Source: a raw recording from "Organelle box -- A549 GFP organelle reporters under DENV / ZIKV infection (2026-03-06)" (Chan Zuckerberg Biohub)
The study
Live A549 human lung adenocarcinoma cells, each well carrying one GFP-tagged organelle marker (MAP4, TOMM70, VPS35, ATG101, ATP1B3 or PEX3), were imaged in 3D every 6 h on a spinning-disk confocal in two uninfected wells, a dengue-infected well and a Zika-infected well.

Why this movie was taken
It is one of 9 fields from dengue well C5 with this marker; the collection allows comparison with Zika (D5) and uninfected (A5, B5) wells. It was not chosen for what it shows. Left: GFP-tagged ATP1B3, a plasma membrane marker, as a maximum projection that may not span the cells' whole depth (gamma 0.7, fixed contrast, brightest parts can saturate). Right: label-free phase of the same field, one plane, reconstructed from brightfield. No channel reports which cells are infected. There are only 4 frames, at 0, 6, 12 and 18 h after the first; filming began a few hours after virus was added, exact delay and dose not given. Scale 0.353 µm per pixel. Cells can move, divide or detach unseen between frames. No correction for bleaching, drift or focus. Fields of one well may overlap and are not independent replicates.

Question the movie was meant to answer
Do the distribution or brightness of the ATP1B3 marker, and the shape, number or arrangement of the cells, change over 18 h in a dengue-exposed well, and does any change differ from that in the other wells?

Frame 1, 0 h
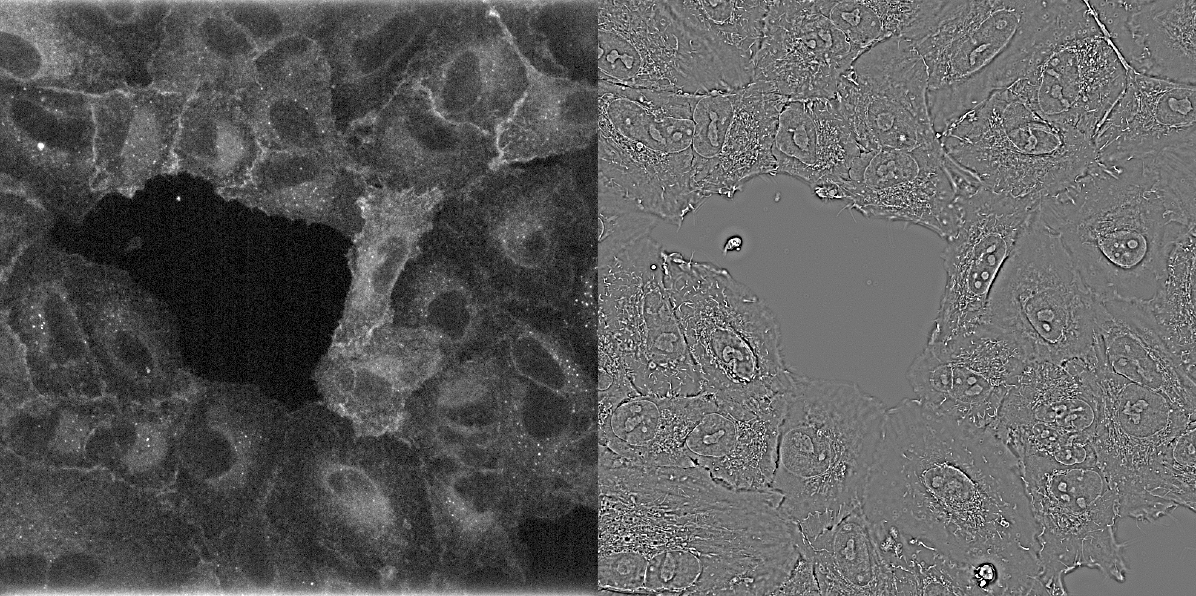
These A549 cells form an epithelial-like sheet, and the experiment asks whether dengue exposure alters their surface or their arrangement. ATP1B3 is the β3 subunit of the Na⁺/K⁺-ATPase. In other work, β subunits help the catalytic α subunit fold, leave the ER and reach the plasma membrane, where the pump maintains the ion gradients behind membrane potential and cell volume. Dengue enters by endocytosis and replicates on remodelled ER, so infection could disturb the marker's synthesis, delivery or turnover, or eventually kill cells. GFP reports where the tagged subunit is, not pump activity.

At this first time point, the sheet looks largely healthy. Cells are flat and spread, with clear nucleoli in phase, around a cell-free gap whose bordering cells have finely scalloped margins and could migrate into it. ATP1B3 covers cell surfaces and sharpens along some contacts, where two membranes meet or stand upright. Haze around the dark nuclei and scattered puncta probably include subunit in the secretory and endocytic pathways. Marker level varies between cells: an elongated cell and its neighbours beside the gap are much brighter, likely from uneven expression. Neither this variation nor two compact, refractile bodies, possibly dead cells, identifies infection, and a few hours after virus addition overt damage would be early.

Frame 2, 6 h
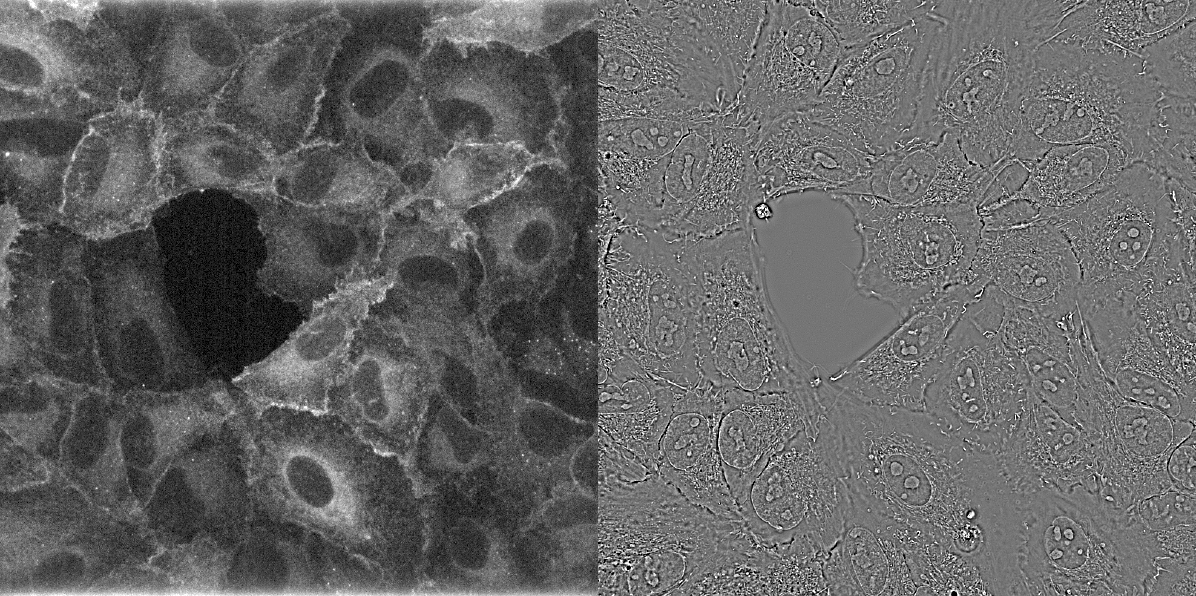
The sheet is closing its cell-free gap: the opening has shrunk to roughly half its area, and the smaller gap at the field's corner is now covered. Bordering cells have probably crawled in by actin-driven protrusion, since a dim cell on the right now fills former open space with a broad, ruffled lamella, while a bright, spread cell lines the gap below it. The left and upper margins are smoother, perhaps held under tension or protruding less. Division could contribute, but 6 h sampling would miss it.

ATP1B3 now sharpens along more contacts and stands out as haze around several nuclei, most strongly in one cell below the gap, while puncta look sparser. Greater cell contact and continued synthesis through the ER could explain this, but so could a focus shift. Dengue also remodels ER, yet one bright perinuclear rim cannot identify infection. Nuclei and nucleoli remain intact, without widespread rounding, so the cells show no overt cytopathic damage.

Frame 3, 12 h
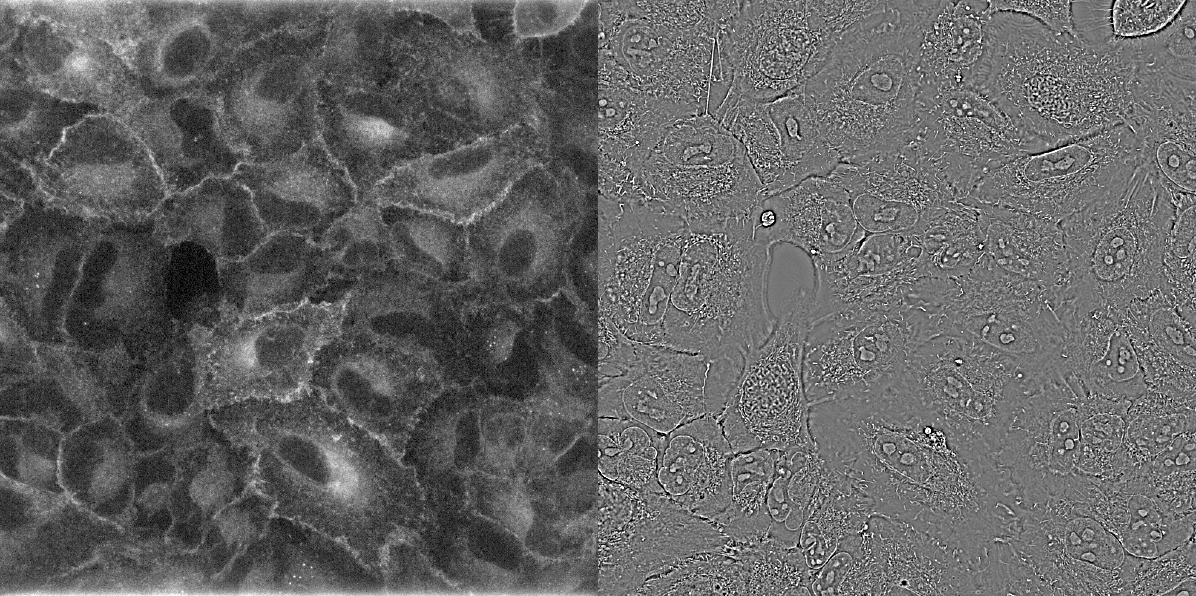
The sheet has almost sealed its central gap while some of its cells enter mitosis. The heart-shaped opening is now a small oval, roughly a sixth of its 6 h area (about 330 against 2,000 µm²). Cells on the right have advanced, and a thin, dim lamella appears to cover the lower end. The bright cell that bordered the gap, probably the same one, has broadened and now meets neighbours along most of its edge, so adhesion and motility still work. At least two nuclei, one just below the gap and one at upper right, have lost visible nucleoli and filled with coarse, thread-like texture inside an oval outline. This is probably chromatin condensing in prophase, so division is under way and can add to the crowding. A compact cell at the upper right edge, held by fine retraction fibres, may also be rounding for mitosis or retracting.

ATP1B3 haze sits beside the nucleus in several cells, as it already did in some at 0 h, and a few nuclei, mainly at lower left, are notched or lobed around the organelle-filled cytoplasm next to them. The haze probably reflects subunit in Golgi, endosomes or crowded ER. Dengue-driven ER remodelling could dent nuclei this way, but so could crowding, migratory polarity or a thicker cell centre. Contacts remain labelled, so surface delivery has not visibly failed, and there is no widespread rounding or loss.

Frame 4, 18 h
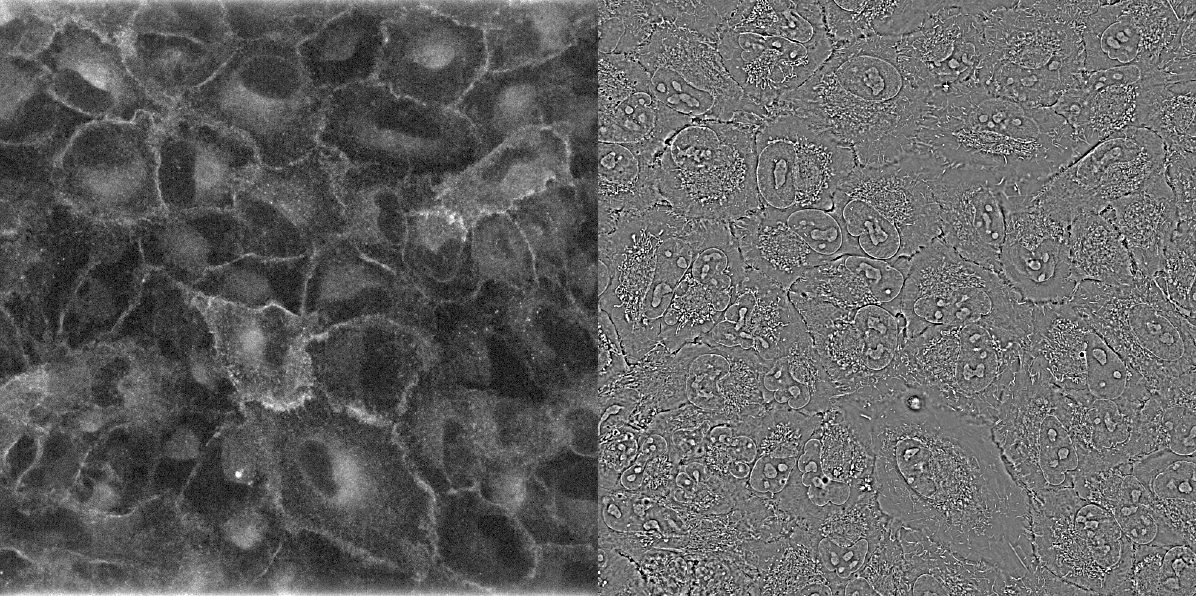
The sheet has closed over its last central opening and become crowded, and many of its nuclei are now deformed. Cells occupy the former oval and meet along thin, ATP1B3-labelled contacts, with no bare patch there in either channel. Migration probably finished the closure, with pressure from neighbours helping. Visible nuclei number more than 50, against about 35 at 0 h, and are densest at lower left. The likely prophase cells at 12 h make division a probable contributor, alongside cells moving in; no separating daughter pair was caught.

About a third of the nuclei are now notched, crescent-shaped or deeply lobed, compared with a few at 0 h. They bend around a rounded cytoplasmic mass, often finely grained and rimmed by granular organelles, probably mitochondria. In other work dengue and Zika gather ER into large perinuclear replication compartments [PMC10754076], which could press on nuclei like this. Golgi, centrosomal organelle clusters, crowding or faulty mitosis could do the same, and nothing here reports virus. Nuclear outlines and nucleoli stay sharp, without widespread rounding or loss, so the cells deform without overt death.

Juxtanuclear ATP1B3 haze occupies some of these hollows but is not clearly stronger overall, giving little sign of progressive retention inside cells. The bright cell beside the old gap keeps a ruffled, ATP1B3-rich lower margin, perhaps folded or overlapping membrane, and the elongated bright cell at upper right has a similar concentration at one end. One bright punctum at lower left could be an endosome, lysosome or debris. Flat, spread cells now occupy the place of the compact upper-right cell, which may have respread, divided or left.

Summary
A549 cells form an adhesive, motile epithelial-like sheet. They carry ATP1B3, the Na⁺/K⁺-ATPase β3 subunit, on their surfaces and, probably, in secretory and endocytic compartments. In other work, β subunits help the pump fold and reach the plasma membrane [PMC8192048]. At 0 h, flat cells surrounded an opening of about 4,700 µm², and ATP1B3 marked surfaces, some contacts, scattered puncta and haze beside some nuclei. By 6 h, bordering cells had more than halved the opening, probably by actin-driven crawling, and ATP1B3 outlined more contacts. By 12 h, only a small oval of about 330 µm² remained, and at least two nuclei were probably in prophase. By 18 h, cells had closed the opening and met along labelled contacts. Visible nuclei had risen from about 35 to more than 50, through division, cells moving in, or both, and were crowded most at lower left. About a third of nuclei were by then notched or lobed around a perinuclear cytoplasmic mass, compared with a few at 0 h. Their outlines and nucleoli stayed sharp, and no widespread rounding or detachment appeared, so adhesion and spreading persisted throughout.

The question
Partly. Across 0–18 h, the cells closed the gap and packed more densely, and more of them had ATP1B3-lined contacts from 6 h onward. Nuclear shape changed most late, with notching at 12 h and frequent deep lobing at 18 h. Juxtanuclear ATP1B3 was present from 0 h and showed no clear net increase, while puncta were most evident at 0 h. Cell brightness rose by about a fifth by 6 h and then drifted back. In one field from another part of the dengue well, one Zika field and three uninfected fields, signal also rose by 6 h and cells also covered more ground, so neither change is specific to dengue. Bright juxtanuclear ATP1B3 also appears in an uninfected field. Lobed nuclei occur there too, but looked fewer and shallower than in this field at 18 h, while the Zika field showed similar perinuclear masses. That fits a flavivirus effect without proving one: the comparison was by eye, density differs between fields, and no channel identifies infected cells. No frame shows overt cytopathic damage; focus, cell thickness and bleaching limit finer judgement.

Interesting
1. At 6 h, the gap's left border was smooth while its right border was ruffled. Cells may close it by combining tensioned edges with lamellar crawling. Edge shapes are clear; mechanism is uncertain. Image actin and myosin every few minutes, then inhibit Rac or myosin.

2. By 18 h, many nuclei were lobed or crescent-shaped around a rounded mass rimmed by granular organelles. In other work dengue and Zika concentrate ER into perinuclear replication compartments [PMC10754076]; Golgi, crowding or faulty mitosis could also indent nuclei. The shapes are clear; their cause is unknown. Score nuclear shape blind across all wells at matched density, and co-stain ER, Golgi, lamin and dengue NS3 or dsRNA.

3. A large cell below the gap, probably the same one throughout, stayed broadly spread while neighbours crowded. It may be polyploid, senescent or strongly adherent. Its spreading is clear; its identity across gaps is probable and its state a guess. Track it more often, measure DNA content and stain for senescence markers and focal adhesions.

